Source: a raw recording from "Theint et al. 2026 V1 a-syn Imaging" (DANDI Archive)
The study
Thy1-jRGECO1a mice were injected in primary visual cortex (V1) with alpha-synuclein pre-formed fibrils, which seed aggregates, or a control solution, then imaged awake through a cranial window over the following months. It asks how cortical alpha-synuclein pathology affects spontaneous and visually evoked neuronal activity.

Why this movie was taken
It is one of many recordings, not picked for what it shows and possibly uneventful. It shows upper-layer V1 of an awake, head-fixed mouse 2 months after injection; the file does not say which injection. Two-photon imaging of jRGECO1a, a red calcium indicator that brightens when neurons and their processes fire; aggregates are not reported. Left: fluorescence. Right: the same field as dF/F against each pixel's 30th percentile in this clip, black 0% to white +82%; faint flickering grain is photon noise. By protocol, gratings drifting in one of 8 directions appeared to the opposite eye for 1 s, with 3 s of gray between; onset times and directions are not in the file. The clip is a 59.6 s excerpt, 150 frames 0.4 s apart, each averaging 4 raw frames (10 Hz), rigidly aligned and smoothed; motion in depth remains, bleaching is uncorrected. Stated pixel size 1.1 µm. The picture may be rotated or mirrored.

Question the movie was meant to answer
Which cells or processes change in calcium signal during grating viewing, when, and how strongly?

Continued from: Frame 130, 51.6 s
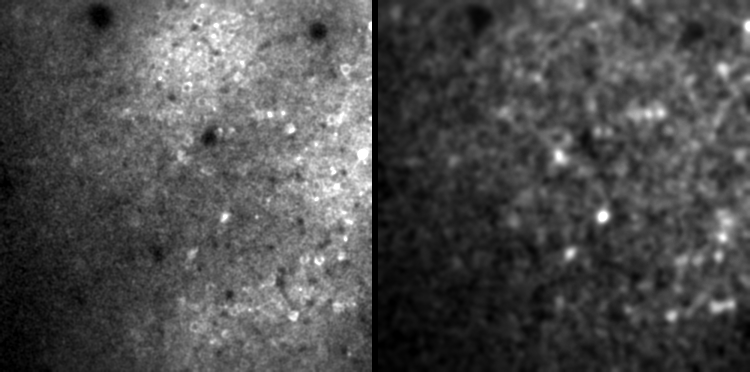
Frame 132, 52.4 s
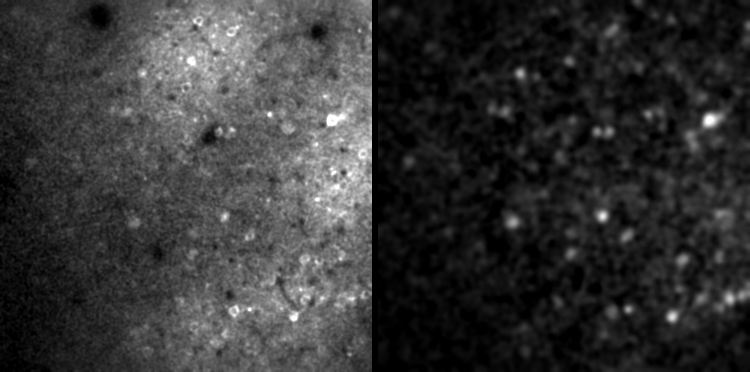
V1's shared activity winds down, leaving a few neurons with raised calcium. The neuropil eases by 52.0 s and halves again by 52.4 s, when it is still above baseline. The elevation lasts about as long as a 1 s grating, and a stepwise decline over 0.8 s is compatible with calcium clearance after shared input ends, although the preceding movement means arousal may have enlarged it.

The clearest firing is in a compact soma well below the central vessel: it stays intense through 52.0 s and remains raised at 52.4 s as the haze falls away. A soma near the more active edge, visible as a ring at 51.6 s, brightens by 52.0 s and fills strongly by 52.4 s, probably through spiking. The soma just below the vessel fades in the meantime.

The row of spots seen at 51.6 s holds its position as it dims, so these are probably separate small processes rather than a smeared cell. The leading neuron of 19.2 s is a broad dim ring at 52.0 and 52.4 s, as at 20.4 s. The field therefore still lies in the slightly different plane, and cells that are new here, including those on the dimmer side and in the upper patch, remain uncertain.

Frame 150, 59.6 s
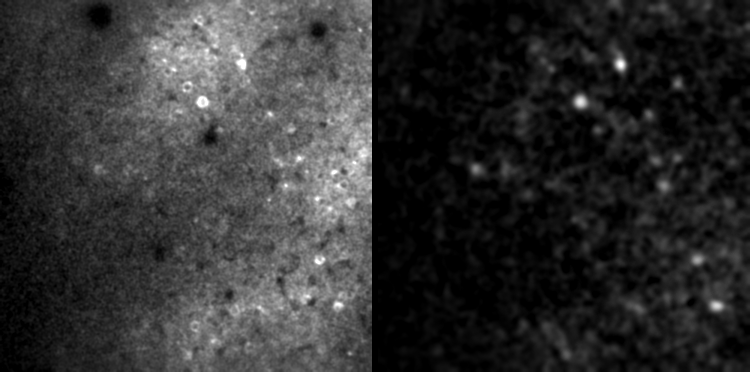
V1 completes one more quiet–active–quiet cycle and begins another as the clip ends. The neuropil is down by 52.8 s, 4 s after the previous collapse, lifts only slightly at 53.6 s and is low at 54.8 s. It is high at 55.6–56.0 s with a few intense somata, near baseline again at 57.2 and 58.4 s, and raised at 59.6 s. This fits the 4 s rhythm, as grating-driven synaptic input would, but stimulus onsets remain unknown.

A soma toward the more active edge fires strongly at 54.0 and 54.4 s, in the quiet phase. One upper-patch soma is bright at 56.0 s, a faint ring at 58.4 s and intense at 59.6 s, so it probably fired in both active phases. A neighbour at the patch's lower border switches on by 58.8 s and stays intense to the end, which supports sustained spiking that began before the haze rose.

A soma well below the central vessel is raised at 53.6 and 57.2 s but not at 56.0 s, and part of the 53.6 s pattern returns at 58.4 s. Landmarks in silent tissue stay close to their usual appearance in these frames, so recurrent firing by a quiet-phase set is at least as likely as a return of the same depth.

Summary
Upper-layer V1 works here as a sparse network. Spikes load calcium into a few jRGECO1a-labelled somata, while the neuropil reports pooled calcium in dendrites and axons. The active set changed throughout. Neuropil rose about every 4 s from start to end, within 0.4 s of each multiple of 4 s; the rises near 12, 28 and 32 s were weak, and the strongest came at 20.0 and 51.6 s. It fell over 0.4–1.2 s each time, with near-silence at 11.2–12.8, 28.8–30.4, 37.2–38.0 and 48.8–50.8 s.

Some neurons recurred. The soma leading at 19.2 s fired again at 32.8, 34.8–35.2 and 44.8–47.2 s. One dimmer-side soma was raised at 16.8, 20.8, 24.8, 36.8, 48.8 and 56.8–57.6 s, mostly just after the neuropil peak. A soma at the upper patch's edge was raised at 44.0, 56.0 and 59.6 s.

The tissue blurred at 50.8–51.2 s, and the focal plane probably shifted slightly at 19.6–20.4 and 51.6–52.4 s. Elsewhere vessels, nuclear holes and quiet rings stayed in place, so most handovers between neurons are probably real. The injection is unknown, so nothing here can be attributed to alpha-synuclein.

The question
The movie answers this partly. It shows which cells change and when, but without onset times it cannot assign changes to gratings, or to a direction. The 4 s period matches the protocol; two other grating recordings, one from this mouse, share it, and a spontaneous recording from another mouse does not. Stimulus-locked input is therefore likely, directly or through behaviour. Screen light is unlikely, since vessels barely brighten. The best candidates for real firing are the 19.2 s leader, including its gradual decline from 21.2 to 23.2 s and its signal from 44.8 to 47.2 s; the upper-patch edge soma; the edge-side soma at 24.0–24.4 s; and the lower soma at 40.4 s. The strongest somata reach the +82% display limit; most others are much weaker. At the neuropil peaks the whole field is usually 10–25% above baseline, and 34% at 51.6 s.

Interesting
1. The dimmer-side soma is locked to the rhythm but lags the neuropil peak by roughly 0.8 s. It could respond to grating offset, or late in a grating. The 19.2 s leader instead fires at many phases and shows no significant locking. Confidence is moderate for the timing and low for the cause. Test with stimulus times and many repeats.

2. The rhythm could be visual or behavioural. V1 neuropil responds reliably to gratings [PMC5519560], and its falls here are compatible with the 110–180 ms half-decay reported in Thy1-jRGECO1a lines under anesthesia [PMC6181368]. Yet in other work sound-evoked V1 activity was predicted by small body movements [PMC9905016], and the two largest rises here coincide with tissue shifts. Test with running, face and pupil records, plus a calcium-insensitive second fluorophore.

3. Several compact spots near the more active edge stay bright in all the frames above, with little matching dF/F. They could be lysosomal indicator accumulations, known for jRGECO1a [PMC4846379] and these Thy1 lines [PMC6181368], or autofluorescent lipofuscin; small cell bodies or processes are also possible. Confidence is low. Test with LAMP1 staining, emission spectra, and comparison between injection groups and ages.

